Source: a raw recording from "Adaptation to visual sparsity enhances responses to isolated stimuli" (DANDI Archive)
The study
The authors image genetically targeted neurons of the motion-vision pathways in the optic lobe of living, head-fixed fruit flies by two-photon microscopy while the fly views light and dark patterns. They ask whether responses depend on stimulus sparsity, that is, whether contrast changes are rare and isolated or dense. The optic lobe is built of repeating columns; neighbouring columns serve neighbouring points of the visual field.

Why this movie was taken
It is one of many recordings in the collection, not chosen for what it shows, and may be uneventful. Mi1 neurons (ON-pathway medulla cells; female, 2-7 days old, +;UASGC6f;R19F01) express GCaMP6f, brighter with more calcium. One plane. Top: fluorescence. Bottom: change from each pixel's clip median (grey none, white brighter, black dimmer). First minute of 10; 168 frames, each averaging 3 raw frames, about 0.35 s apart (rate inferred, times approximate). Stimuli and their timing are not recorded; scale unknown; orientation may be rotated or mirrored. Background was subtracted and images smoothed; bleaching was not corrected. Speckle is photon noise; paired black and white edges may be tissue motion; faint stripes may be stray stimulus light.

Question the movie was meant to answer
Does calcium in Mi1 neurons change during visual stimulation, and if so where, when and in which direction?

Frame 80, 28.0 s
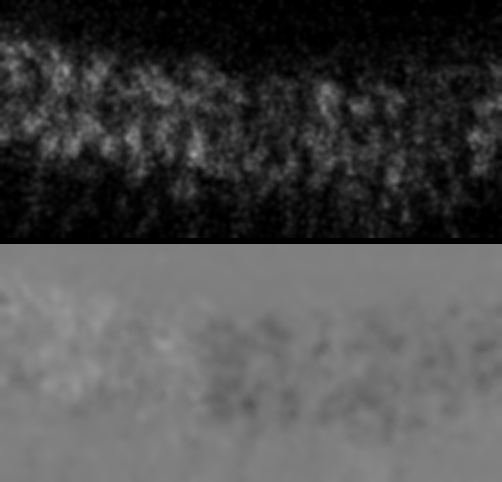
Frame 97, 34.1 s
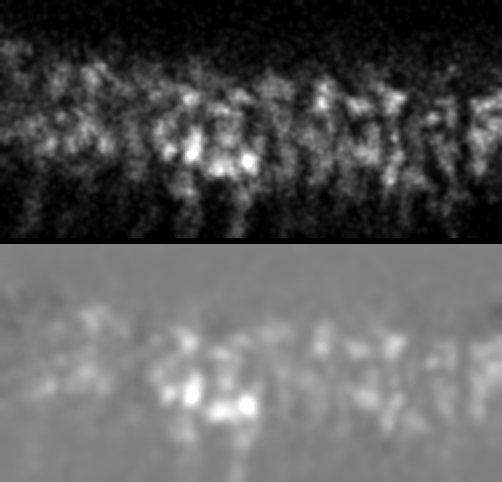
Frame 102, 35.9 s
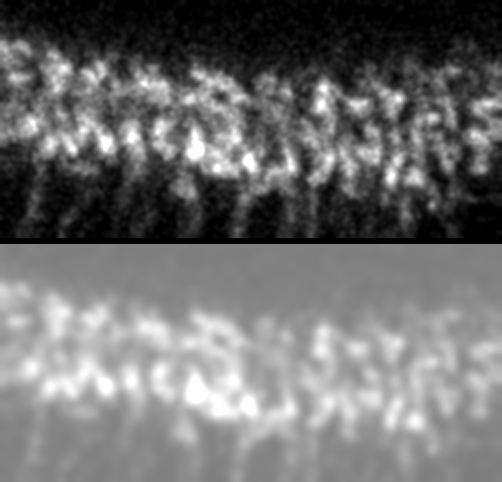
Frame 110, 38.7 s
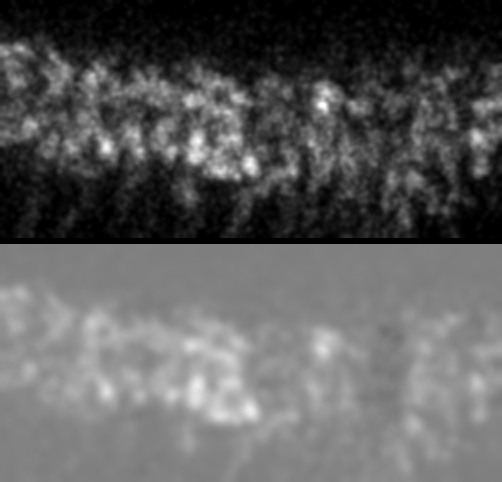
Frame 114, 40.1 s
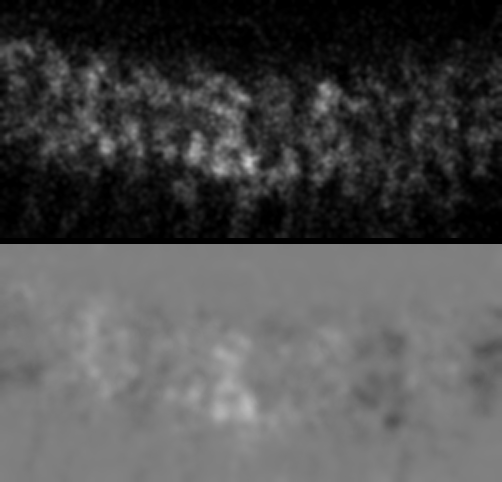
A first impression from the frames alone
Ordered calcium peaks cross the row in both directions and at two apparent speeds. Frames: a second peak rides on each strong shared rise. It runs far to near at 25.6-26.6 s, near to far at 37.3-38.0 s and 44.4-45.8 s, and far to near at 54.0-55.4 s. The first two cross the row in about 0.7 s, the last two in about 1.3 s. Established: neighbouring columns view neighbouring points, and Mi1 responds to brightening. Inference: bright patterns move across the field in opposite directions at about two speeds. Sampling at 0.35 s makes the speed ratio rough, and a tilted edge would change the apparent speed.

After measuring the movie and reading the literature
Moving light sweeps across fly visual columns
Four times in a minute, a peak of calcium passes in order from column to column along a row of fly visual neurons, twice in each direction, almost certainly because bright patterns were moved across the fly's view.

Two tests the claim needs could not be run: alignment with stimulus logs and a fit at full frame rate. The cause of what follows is therefore inferred.

Mi1 cells sit one per column in the fly medulla and gain calcium when their point of view brightens (established). A bright pattern moved across the view should light columns in order, and that is what is seen. In 25 bins along the row, 4 of 4 reported crossings are ordered: A right to left in 0.80 s, B left to right in 0.84 s, C left to right in 1.36 s, D right to left in 1.34 s, with rank correlations of at least 0.99. A scan of the clip returned these four only; shuffling columns gave a hit in 0 of 40 clips. Early flashes have almost no lag, tissue shifts are below a pixel and saturation is negligible. Two details need correcting: the faster sweeps take about 0.8 s, and the rise beneath A, B and C is itself weakly ordered, with C starting almost at that rise.

In three other flies filmed in the first minute, 8 of 12 crossings repeat, all 8 in the same direction and at nearly the same times: B and C in all three, D in two. Sweep A does not repeat reliably; its order changes with the window. Two clips from 6.9 minutes have none, and the scan would have found most sweeps of 0.4 x F0 there, though it misses many at 0.2. I infer a shared sequence of moving patterns at the start of recordings.

The first reader's two speeds are seen as two crossing times in this movie. They are not established as two stimulus speeds. The B to D lag ratio is alike in three flies (0.65-0.76), which favours two speeds, while B to C ranges from 0.46 to 1.09, which favours one speed at different angles to the row or reflects sampling. A curvature test did not decide. A bright bar, a light edge and a rebound behind a dark feature also remain possible.

Averaging three raw frames can distort the speed ratio but cannot create an order that reverses between events. The clip covers one minute of ten and one plane.

The dataset record names no moving stimulus, and the source paper was not found, so it is unread. The nearest paper opened, PMC13211874, reports Mi1 light responses and receptive fields; only the row display is left, and it follows from retinotopy. The result is real and expected, and of use mainly for recovering stimulus timing.

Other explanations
1. One stimulus speed in directions at different angles to the row. For: the same-direction lag ratio B/C differs among flies: 0.63 [0.58-0.69], 0.85 [0.68-1.05], 1.09 [0.86-1.47], 0.46 [0.22-0.72]; in 905 B and C do not differ. Against: B/|D| is similar in the three readable flies, 0.65 [0.59-0.72], 0.76 [0.63-0.93], 0.70 [0.57-0.82], and directions never flip. About 45%.
2. Two real stimulus speeds. For: the B/|D| agreement, and pooled AB/CD ratios 0.63, 0.51, 0.52, though the last two include the unreliable A. Against: the varying B/C. Plateaus from 0.355 s sampling can distort B/C. About 45%.
3. Spontaneous travelling activity. Against: matching times and directions in other flies. Under 2%.
4. Tissue motion, scan timing, bleaching, display scaling. Against: sub-pixel shifts, near-zero flash lag, reversal of direction. Under 1%.
5. Stray stimulus light. Against: signal confined to the neuropil band with cellular texture. Under 2%.
6. A dark feature with a bright rebound behind it. The trough also moves in D (rho -0.97) and partly in A (-0.67), not clearly in B (0.29) or C (-0.28). A staggered rise on a decaying baseline gives the same. About 25% as the form of the stimulus.

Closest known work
Nearest opened: PMC13211874 (passages). Same: two-photon GCaMP6f in Mi1, transient at light onset, plateau, return to baseline, local fast-ON receptive field. Differs: responses averaged over aligned cells; no peak order along a row in the passages read; its ON/OFF edge tests in those passages are on C2 and C3. What is left as new: only the display of the order in one row, which follows from retinotopy.
PMC7069908 (passages): review; Mi1 as a fast band-pass input to the centre of T4. Mechanism only.
PMC10522332 (passages): sorts T4/T5 ROIs by light versus dark edges, which makes an edge probe plausible; not Mi1 order.
PMC8371135 and PMC5737883: passages opened; nothing on row order found.
PMC7568266 was requested and is not in the open collection.

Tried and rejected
Shear-sum search with a column-permutation null found nothing in any movie, including sweeps plain by eye; discarded because flashes inflated the null, and replaced by the peak-order scan, then checked by shuffling and injection.
Curvature test of AB against CD (scale 0.62, residual 0.125 frame with or without a quadratic term) does not separate tilt from speed.
Results against or beside the reading: sweep A does not hold across windows in 876 and 905, and the one favourable window in 905 (71-78, rho -0.94) is not counted as a repeat. The scan's other hits in 905 (frames near 42 and 101) and 926 (near 26) are outside B, C and D; one 905 flash at frame 42 has an ordered lag (0.036 frame per bin, rho 0.84) and one 876 flash a small one (0.011, rho 0.66).
Shared falls: A and B weakly ordered (rho -0.65, -0.54), C and D not.
First drift check failed on a library argument; rerun.
Processing: the clip averages 3 raw frames, is smoothed and is one plane of the first minute. Averaging blurs peak times and makes plateaus, so it can distort the speed ratio; it cannot create an order that reverses between events and is lost on shuffling columns. Choosing the first minute is what captures the sweeps, so they say nothing about the other nine minutes.

